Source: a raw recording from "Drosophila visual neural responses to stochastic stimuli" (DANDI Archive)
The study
The authors image neurons of the motion-detection circuit in the optic lobe of living fruit flies viewing visual stimuli, and alter ion channel expression in single cell types to ask how the timing of excitatory and inhibitory inputs sets the speed tuning of motion detection.

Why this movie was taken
It is one of many recordings in the collection, from a female control fly with no manipulation listed (Mi4_GC6f). Mi4 neurons, inhibitory medulla inputs to the direction-selective T4 cells, carry GCaMP6f (brighter when calcium rises). One two-photon fluorescence panel (930 nm excitation), fixed contrast, enlarged 2x. It runs 0 to 59.69 s in 195 frames, about 0.31 s apart; each averages 4 raw frames, so faster changes are blurred. Times assume 13 Hz; the series header says 3 Hz, taken to be an error. The clip is raw frames 1425-2204 of 11369. What was shown during it, and when, is not stored. Stored frames appear already motion-corrected, which can leave black margins and jumps; bleaching is uncorrected. Horizontal stripes or uniform flicker are probably stray stimulus light. Scale is not recorded; the picture may be rotated or mirrored. The clip was not chosen for its content and may be uneventful.

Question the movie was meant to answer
Does the calcium signal of Mi4 neurons change over time during a visual stimulus session in a control fly, and if so, where and how?

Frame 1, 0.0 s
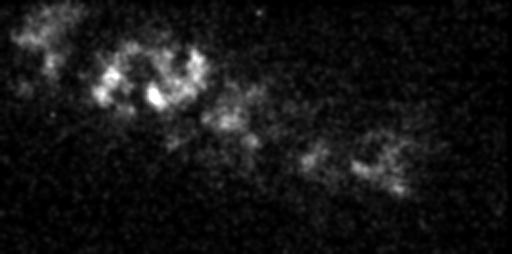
Mi4 neurons are columnar cells of the fly's medulla, repeated roughly once per visual column so that neighbouring cells view neighbouring points in space. Other work shows that they are GABAergic, depolarise when their patch of the scene brightens, and tend to hold that response rather than drop it quickly. Their axon terminals in the deepest medulla layer contact T4 dendrites on one side, offset from the faster excitation by Mi1 and Tm3. This offset, slow inhibition helps T4 prefer one direction, and its timing should help set the preferred speed. The wider study tests that by altering ion channels; this control fly shows Mi4 with its normal channels, as calcium entry reported by GCaMP6f.

At this moment, the Mi4 arbors form a slanting band of separate clusters, probably a row of neighbouring columns in one layer. One cluster is much the strongest, with neurites looping around unlabelled gaps and a compact, very bright swelling, probably a varicosity; arbors farther along the band are dim. One frame cannot separate high calcium from more indicator or more membrane in the focal plane, so this serves as a baseline. Only changes within the same arbor over time will reveal activity.

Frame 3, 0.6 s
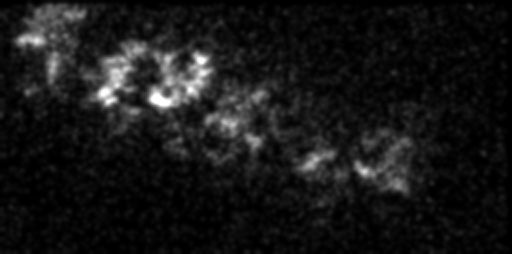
The strong Mi4 arbors show no clear calcium response in this first half second. The strong cluster stays strongest and the arbors farther along the band stay dim. Two other arbors do gain signal in the latest frame: the outermost arbor beside the strong cluster by roughly 15 to 30%, and a small arbor toward the dim end by about a quarter. The outline of the arbors changes too: the brightest swelling becomes a crescent around a small unlabelled gap, and fine neurites sharpen in several columns at once, including the dim ones.

Calcium alone would brighten or dim branches in place, so this shared change of shape is more probably the living brain moving slightly, bringing a neighbouring slice of the same arbors into focus. A local calcium rise in the outermost arbor cannot be excluded, but one frame does not establish it. The swelling I called a compact varicosity now looks more like part of a neurite curving around an unlabelled process, perhaps another cell's neurite in the same column.

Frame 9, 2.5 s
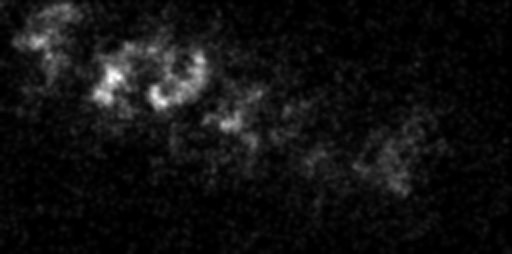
Mi4 calcium stays roughly steady in the strong columns until 2.2 s, then the signal drops in nearly every column in the last frame. By 2.5 s the ring, its bright crescent, the outermost arbor and the last cluster toward the dim end have each lost about 30%, the facing arm of the strong cluster about 20%, and the small arbor just beyond the cluster least. A shared fall in calcium is plausible, for example if the scene changed for many columns at once. The faint stray light outside the arbors, probably leaking from the visual stimulus, also dips in this frame, but it is far too weak to account for the loss. One frame cannot establish a calcium drop, and a brief loss of excitation light or a change of focus would look similar.

The small arbor toward the dim end behaves differently earlier on: its bright streak weakens by about 1.2 s, stays low, and is almost lost at 2.5 s. Calcium may be falling there alone, but its fine neurites also blur, so a slow drift out of the focal plane is at least as likely. What I called one strong cluster may be two neighbouring Mi4 arbors; if so, they should be followed separately.

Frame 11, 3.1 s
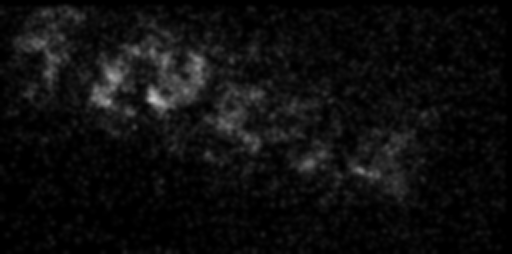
The Mi4 signal falls by about half in almost every column within 0.6 s. By 2.8 to 3.1 s both arms of the strong cluster, the outermost arbor and the middle arbor just beyond the cluster are at roughly half their level of 2.2 s or lower; the last cluster loses about a third. The facing arm and the middle arbor keep nearly the same pattern of neurites as they dim, so the drop in those columns happens in place, as a shared fall in calcium would if Mi4 lost its depolarisation. It coincides with a change in the stray light outside the arbors, which has just begun to fluctuate from frame to frame. That light probably comes from the visual stimulus, so the columns may be responding to its onset.

The compact arbor toward the dim end falls too and regains only a little by 3.1 s, so no column clearly moves the opposite way. A loss of excitation light cannot be excluded from these frames alone, and the ring's texture shifts more than the facing arm's, so movement probably contributes there.

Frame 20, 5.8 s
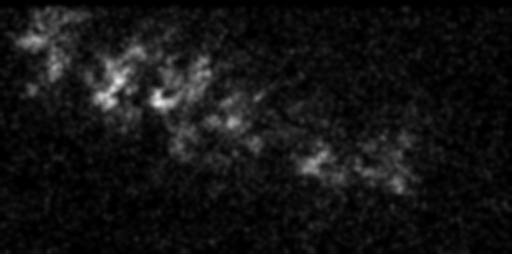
Mi4 calcium is probably recovering gradually in several columns while the stray light, probably from the visual stimulus, keeps fluctuating. The crescent regains some signal by 3.4 s and then wavers. The facing arm and outermost arbor climb slowly from about half to near nine tenths or more of their usual level by 5.8 s, and the compact arbor and last cluster rise over the same seconds. A slow return of depolarisation, or adaptation to an ongoing stimulus, would fit, and the return argues against bleaching as the cause of the fall.

The recovery is not uniform. The ring's outer side stays low and its upper arch is faint at 5.8 s, while a patch of neurites emerges from about 4.6 s in the formerly dark tissue between the ring and the next arbor. Loss of one part of an arbor as another appears beside it suggests that the brain is also drifting through the focal plane, so movement probably contributes to the recovery too.

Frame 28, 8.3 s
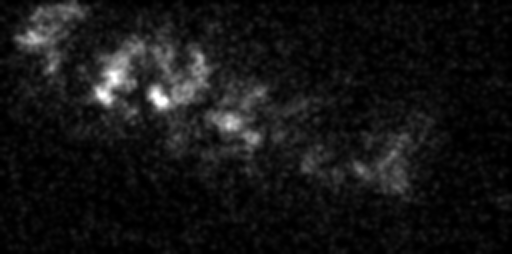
Most Mi4 columns regain signal together in the last two seconds. From 6.5 to 8.3 s the facing arm, outermost arbor, middle arbor and last cluster rise by about 35 to 65%, and the crescent by about a third. The rise follows the end of the fluctuations in stray light at about 6.2 s, so it could be calcium returning once the visual stimulus, which probably produced that light, stopped changing. Together with the fall at 2.5 s, this makes a stimulus-linked change in Mi4 more likely than it seemed.

Movement still shapes the picture. The crescent keeps its hook around an unlabelled gap until 6.8 s, shows it less fully at 7.4 s, and is a compact, very bright spot by 8.3 s. The patch of neurites beside the ring comes and goes. The compact arbor toward the dim end falls, nearly vanishes at 7.1 s, partly returns and is faint again at 8.3 s, against the trend of its neighbours. That column may view different contrast, but a tilt of the tissue would do the same.

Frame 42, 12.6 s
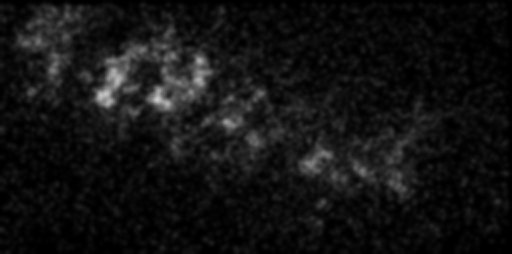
The Mi4 columns hold a high calcium signal for nearly four seconds and then lose it together. The ring and outermost arbor are strongest around 9.5 to 10.5 s, and most columns are still high at 11.7 s. The stray light outside the arbors starts to fluctuate again at 12.0 to 12.3 s, and by 12.6 s the ring, its crescent, the facing arm and the outermost arbor drop by 20 to 35% from the frame before. The middle arbor leads, having dimmed by 12.0 s. This is the second time that a shared fall follows the onset of that light, about ten seconds after the first, so Mi4 probably lost depolarisation in response to the visual stimulus. A movement of the brain triggered by the stimulus would have the same timing.

The ring and facing arm keep their outlines as they fade, which favours calcium. The compact arbor toward the dim end brightens at 12.6 s, so a general loss of light or bleaching does not explain the pattern; that column may view different contrast, or may tilt into focus.

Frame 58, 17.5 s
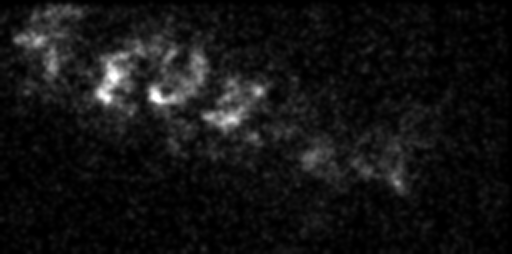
One Mi4 column now gives a clear candidate for a local calcium rise. The middle arbor, next along the band from the ring, stays dim through 16.3 s, then brightens over about a second: its upper tip from 16.6 s, its lower edge strongly by 16.9 s, and both by 17.5 s. The adjacent ring and facing arm keep nearly the same brightness over these frames, so a uniform shift of the brain is a weak explanation. The rise comes as the stray light stops fluctuating, at about 16.6 s, so the column may have depolarised again when the visual stimulus ended. The compact arbor toward the dim end is falling from a peak at 16.6 s, so a local tilt remains possible.

The fall at 12.6 s lasts different times in different columns. The facing arm and crescent regain part of their signal by 13.5 s, although the crescent dips again at 14.2 s. The outermost arbor stays low until about 15.7 s, and the ring's outer side remains below its level before the fall. Mi4 calcium, if that is what changes, therefore recovers in some columns while the stimulus continues and in others mainly near its end.

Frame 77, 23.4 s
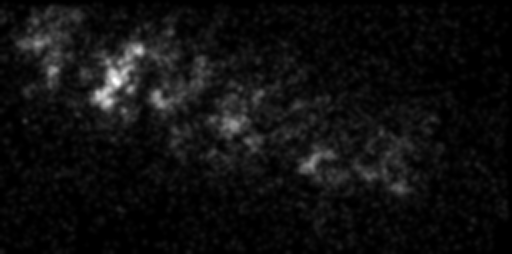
Most Mi4 columns lose signal at the end of this interval, the ring most of all. The ring is strong to 20.3 s, when it forms a nearly closed loop around an unlabelled gap, and its outer side wavers by 21.5 s. The stray light starts to fluctuate again at 22.2 to 22.5 s. By 23.4 s the ring's outer side has lost about 60% of its level at 22.2 s, and the crescent, outermost arbor, middle arbor and the spot beyond it roughly 40 to 50%. This third shared fall, ten seconds after the second, strengthens the case that Mi4 calcium drops when the visual stimulus, the probable source of that light, begins.

The facing arm loses only about 20% and stays bright, which rules out bleaching or a general loss of light. The compact arbor toward the dim end brightens at 22.8 s and sharpens into a short curved neurite. Either column may view different contrast, but the ring's texture also changes, so a tilt of the brain locked to the stimulus could add to the fall.

The middle arbor's rise at 17.5 s was sustained: although its upper tip faded by 18.5 s, its lower edge stayed well above its earlier level until 22.5 s.

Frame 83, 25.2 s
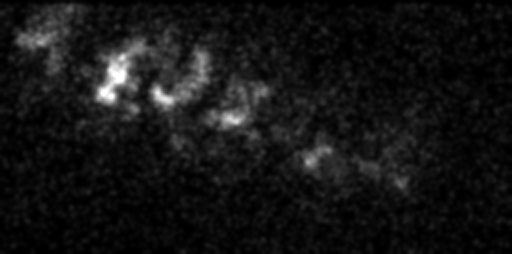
Several Mi4 columns regain part of their signal over about 1.5 s, while the stray light, probably from the visual stimulus, is still fluctuating. The ring is weakest at 23.4 to 24.0 s; its crescent and outer side brighten at 24.3 s, soften at 24.6 s and are strongest at 25.2 s. The facing arm, middle arbor and outermost arbor climb over the same frames, so this is a shared recovery rather than one column's. Mi4 calcium may be returning as the cells adapt to an ongoing stimulus, or as their patches of the scene brighten.

The compact arbor toward the dim end is bright at 24.3 s, when the ring first recovers, softens at 24.6 to 24.9 s and is distinct again at 25.2 s, so it does not simply oppose the ring. Movement still probably contributes: the ring returns as an open U without the upper arch that nearly closed it at 20.3 s, and the dip at 24.6 s comes with blurring in several columns.

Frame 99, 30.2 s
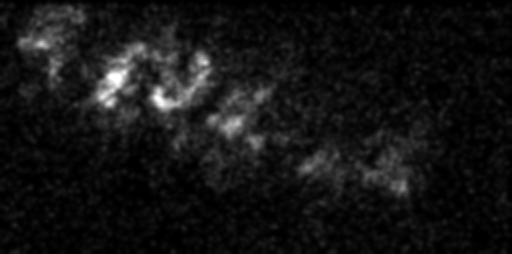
After a shallow dip, several Mi4 columns climb together toward the end of this interval. The stray light stops fluctuating at about 26.5 s. From then to 29.5 s the outermost arbor, crescent and facing arm rise by about 30 to 45%, and the last cluster nearly doubles from its low at 26.8 s to 30.2 s. A gradual return of depolarisation after the visual stimulus ended would fit, as after the earlier bouts.

The columns do not follow one course. The facing arm is dimmest at 26.8 s and has recovered by 27.7 s, when the middle arbor's lower edge peaks and the ring is near its weakest. The crescent then recovers from 28.0 s, and the ring's outer side sharpens into a thin neurite by 30.2 s. The change from blurred to thin neurites points at least partly to focus. The middle arbor's lower edge stays fairly bright.

The compact arbor toward the dim end softens by 28.6 s as the last cluster gains signal. Neighbouring columns may be viewing different contrast, though a slow tilt fits equally well. From 26.8 s a faint arch spans the gap between facing arm and ring, so they may belong to one Mi4 arbor after all.

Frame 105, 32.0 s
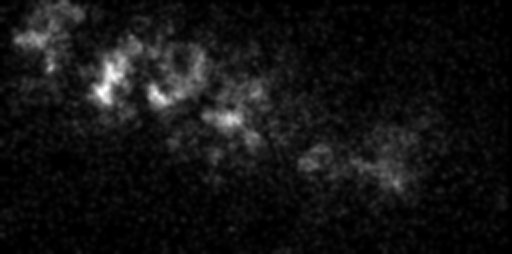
Mi4 calcium shows no clear response here: the facing arm and the ring's crescent stay bright throughout, as does the middle arbor's lower edge, so these arbors probably hold a fairly steady calcium level. The main change is in the ring's outer side. Its thin neurite at 30.2 s is broken and diffuse by 30.5 s, gathers again at 31.4 to 31.7 s, and is diffuse at 32.0 s, with little matching change in the crescent.

The outlines also tend to alternate. At 31.1 and 31.7 s several arbors look granular, with small spots beside the facing arm, whereas at 30.8, 31.4 and 32.0 s they look smoother. Such similar views returning across columns suggest repeated brain movement through the focal plane, perhaps a faster rhythm sampled slowly. The ring's sharpening at 30.2 s was therefore probably focus, not calcium.

The compact arbor toward the dim end fades from 30.8 s and reappears as a small loop at 32.0 s, a change of shape that also favours movement.

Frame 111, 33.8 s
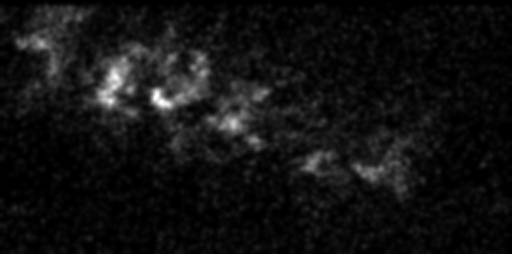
The ring's Mi4 arbor loses and then regains its signal while its nearest neighbours hold theirs. The crescent weakens from 32.3 s, is faintest at 32.9 s along with the outer side, then climbs to a sharp, very bright hook by 33.8 s. The dip begins as the stray light outside the arbors starts to fluctuate again, at 32.0 to 32.6 s, the fourth such onset and again ten seconds after the last. Calcium therefore probably fell in this column in response to the visual stimulus. The outermost arbor and the spot beyond the middle arbor also decline, but the facing arm loses little and the middle arbor's lower edge stays strong, so neither bleaching nor a general loss of light explains the dip.

The response is less uniform than the first ones, as it would be if columns viewed different contrast. The ring also blurs at 32.9 s and returns with crisper, granular neurites, so a slight tilt through the focal plane probably contributes. The compact arbor toward the dim end also softens at 32.9 s and sharpens by 33.2 s, in step with the ring.

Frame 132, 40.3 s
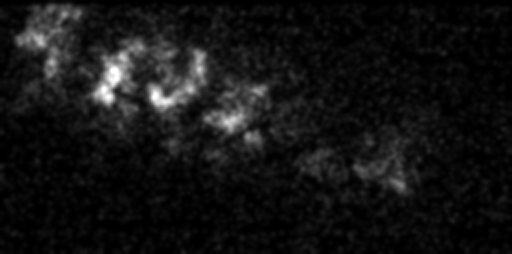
Signal in most Mi4 columns falls and then climbs back over about five seconds. The ring is lowest near 34.5 to 35.1 s and the outermost arbor at 35.1 s, each well below its level at 33.8 s; the facing arm holds better, and the middle arbor is weakest at 36.0 s. The crescent starts to recover at 35.4 s, while the stray light still fluctuates. That light quietens at about 36.5 s, and between 36.9 and 37.8 s the outermost arbor, last cluster and facing arm rise together, with the ring's outer side following by 38.2 s. At 40.3 s the outermost arbor and the ring's outer side exceed their level at 33.8 s, so bleaching is not dominating. Renewed depolarisation once the visual stimulus ended would produce this.

One column behaves unlike the rest. A small loop of neurites appears between the middle and compact arbors at 35.4 s, triples in signal within about 0.6 s and fades over the next four seconds. The fast rise and slow decay, with little change of shape in its neighbours, could be a brief calcium rise in that column. A slice of tissue moving in and drifting out of focus would also fit. The compact arbor ends faint.

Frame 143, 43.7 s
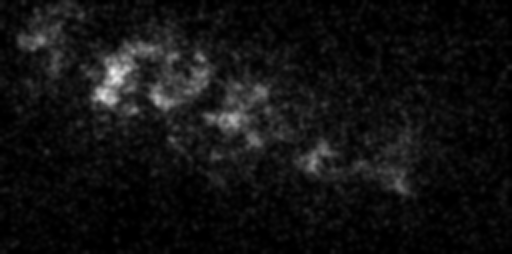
Most Mi4 columns lose signal again once the stray light, probably from the visual stimulus, resumes its fluctuation at about 42.3 s. The ring and crescent ease a little at 41.2 s, then fall mainly after 42.5 s, to roughly 70% of their usual level and diffuse at 43.7 s. The outermost arbor and last cluster lose about a third over the same second, and the facing arm about a seventh. This is the fifth onset of that light and the fifth shared fall, so Mi4 calcium probably drops in response to the stimulus. The nearly steady facing arm argues against bleaching or a general loss of light.

Two columns differ. The middle arbor brightens along its lower edge and upper tip at 41.8 s, just before the onset, peaks at 42.2 s and then fades. The compact arbor toward the dim end is faint until 41.8 s, then grows steadily to a distinct branched shape by 43.7 s, rising as its neighbours fall, as it also did near 12.6 and 22.8 s. That column could view opposite contrast. However, the arch from the facing arm becomes more complete as the ring's outline breaks up, so a tilt that accompanies the stimulus remains possible.

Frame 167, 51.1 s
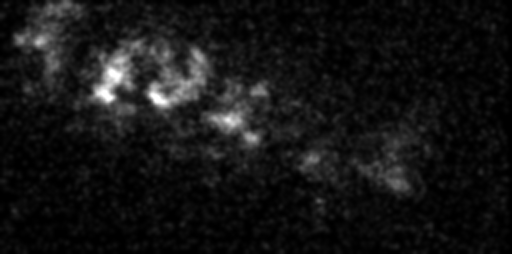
Mi4 calcium probably rises again across several columns after a shared low. The ring is faintest near 44.6 s and the compact arbor toward the dim end at 44.9 s; the outermost arbor and last cluster stay low to about 46.8 s, while the facing arm keeps a bright core. The compact arbor and crescent recover first, by 46.2 s, while the stray light is still fluctuating. It quietens at about 46.6 s, and the last cluster, outermost arbor and middle arbor then climb by 47.7 s, with the ring's outer side strongest at 48.6 s. A return of depolarisation after the visual stimulus would resemble the climbs after earlier bouts, and it again argues against dominant bleaching.

The ring returns as a sharper U around its unlabelled gap after a blurred low, so refocusing probably contributes. The compact arbor rises earlier than its neighbours and is strongest near 47.4 s, so it does not simply oppose the ring. By 51.1 s it fades again while the crescent, facing arm and middle arbor's lower edge stay bright, which could be column-specific calcium or a local tilt.

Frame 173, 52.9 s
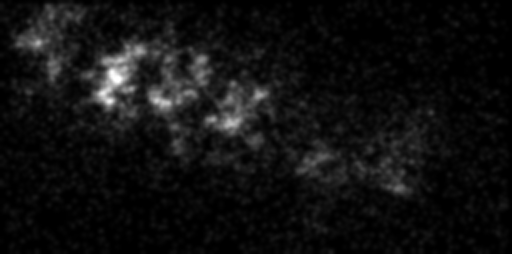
Signal falls in several Mi4 columns in the last frames, as the stray light, probably from the visual stimulus, begins to fluctuate again at about 52.3 s. The ring's outer side softens from about 52.0 s and is broken into pieces by 52.9 s, and the crescent dims in that last frame. The outermost arbor drops by about a quarter from 52.6 s, and the small spot beyond the middle arbor, strong at 51.1 s, fades to a faint patch by 52.6 s. This is the sixth onset, ten seconds after the fifth, and a drop in Mi4 calcium would repeat the earlier response. The facing arm stays bright, so bleaching or a general loss of light does not explain it. A low in the last frame alone cannot show how long the ring's fall lasts.

The middle arbor does not join until the last frame: its upper tip connects with the lower edge as a branched shape from 52.0 s while the spot beyond fades. If these are one cell's arbor, a slight tilt through the focal plane explains them better than calcium, and a faint neurite emerging beneath the ring from 52.3 s fits that too; but the spot may belong to another column. The compact arbor stays dim, with no clear response.

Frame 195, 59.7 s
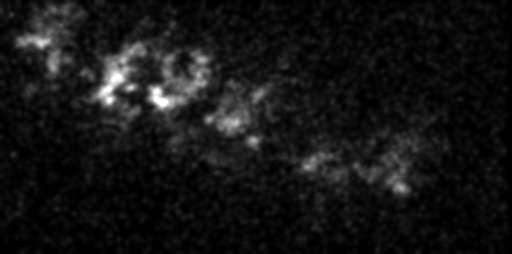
The Mi4 columns part company during this sixth bout of stray light. The ring regains its signal by 53.2 s, is a thin, continuous U by 54.2 s and strengthens to 57.5 s, so its loss at 52.9 s was brief. The outermost arbor, last cluster and the spot beyond the middle arbor instead stay low, the first two until about 57 s, and recover by 59.7 s, after the fluctuation ends near 56.6 s. Columns viewing different contrast could differ in this way. The ring ends as a nearly closed loop around its unlabelled gap, much as at 20.3 s, so a return to an earlier focal plane probably contributes to its gain.

Over the minute, Mi4 signal fell in most columns at each of six onsets of that light, ten seconds apart, and rose again late in each bout or after it. The fall was largest at the first onset and weakest at the last. The light is probably the visual stimulus, so the change is probably a visual response, though movement locked to the stimulus cannot be excluded. The facing and middle arbors do not decline, but the ring and outermost arbor never quite regain their level of the first two seconds.

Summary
Mi4 neurons are columnar medulla cells. Other work shows that they depolarise when their patch of the scene brightens and are GABAergic, contacting one side of T4 dendrites (PMC8891015, PMC5435463), which helps T4 prefer one direction. GCaMP6f reports their calcium here.

The Mi4 arbors formed a row of clusters, strongest in the ring and facing arm, and kept that arrangement. Their signal rose and fell with a period of ten seconds. Faint stray light outside the arbors, probably from the visual stimulus, fluctuated for four to five seconds in every ten, starting near 2.3, 12, 22.3, 32, 42.3 and 52.3 s. At each onset the signal fell in most columns, and it climbed back late in the bout or after it. The first fall was the largest, about half within 0.6 s; the later ones averaged about 20%, and the last was weakest. The facing arm fell little after the first bout, and the compact arbor toward the dim end often rose instead.

Arbor shapes also changed, so brain movement through the focal plane contributed. The facing and middle arbors showed no lasting decline; the ring and outermost arbor never quite regained their level of the first two seconds.

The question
Yes, Mi4 signal changed over time, and the timing makes a visual response probable. It fell with the onset of stimulus light in the ring, outermost arbor, middle arbor, the spot beyond it and the last cluster, and recovered over several seconds. The stray light is far too weak to cause the change, and the nearly steady facing arm in later bouts excludes bleaching or a general loss of light. The facing and middle arbors kept their pattern as they dimmed at the first onset, which favours calcium. What was shown is unknown, and there is no calcium-independent reference, so movement locked to the stimulus cannot be ruled out. Three other control flies had the same ten-second cycle of stray light: signal also fell in one, rose in one and showed no consistent change in the third. The direction seen here is therefore not general.

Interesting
First, Mi4 signal dropped rather than rose when the stimulus began. The display may have been steadily bright between bouts, holding Mi4 depolarised, or fast flicker may recruit inhibition onto Mi4. Both are guesses. The stored stimulus record, or steps of known brightness and contrast, would separate them.

Second, columns differed: the facing arm hardly fell in later bouts and the compact arbor often rose. They could view different contrast, or a stimulus-locked tilt could bring some arbors into focus. A red structural marker and receptive-field mapping would tell.

Third, a small loop of neurites between the middle and compact arbors tripled in signal within about 0.6 s from 35.4 s and faded over four seconds. It could be a calcium rise in one column or tissue passing through focus; my confidence is low. Volume imaging with a red reference would decide.

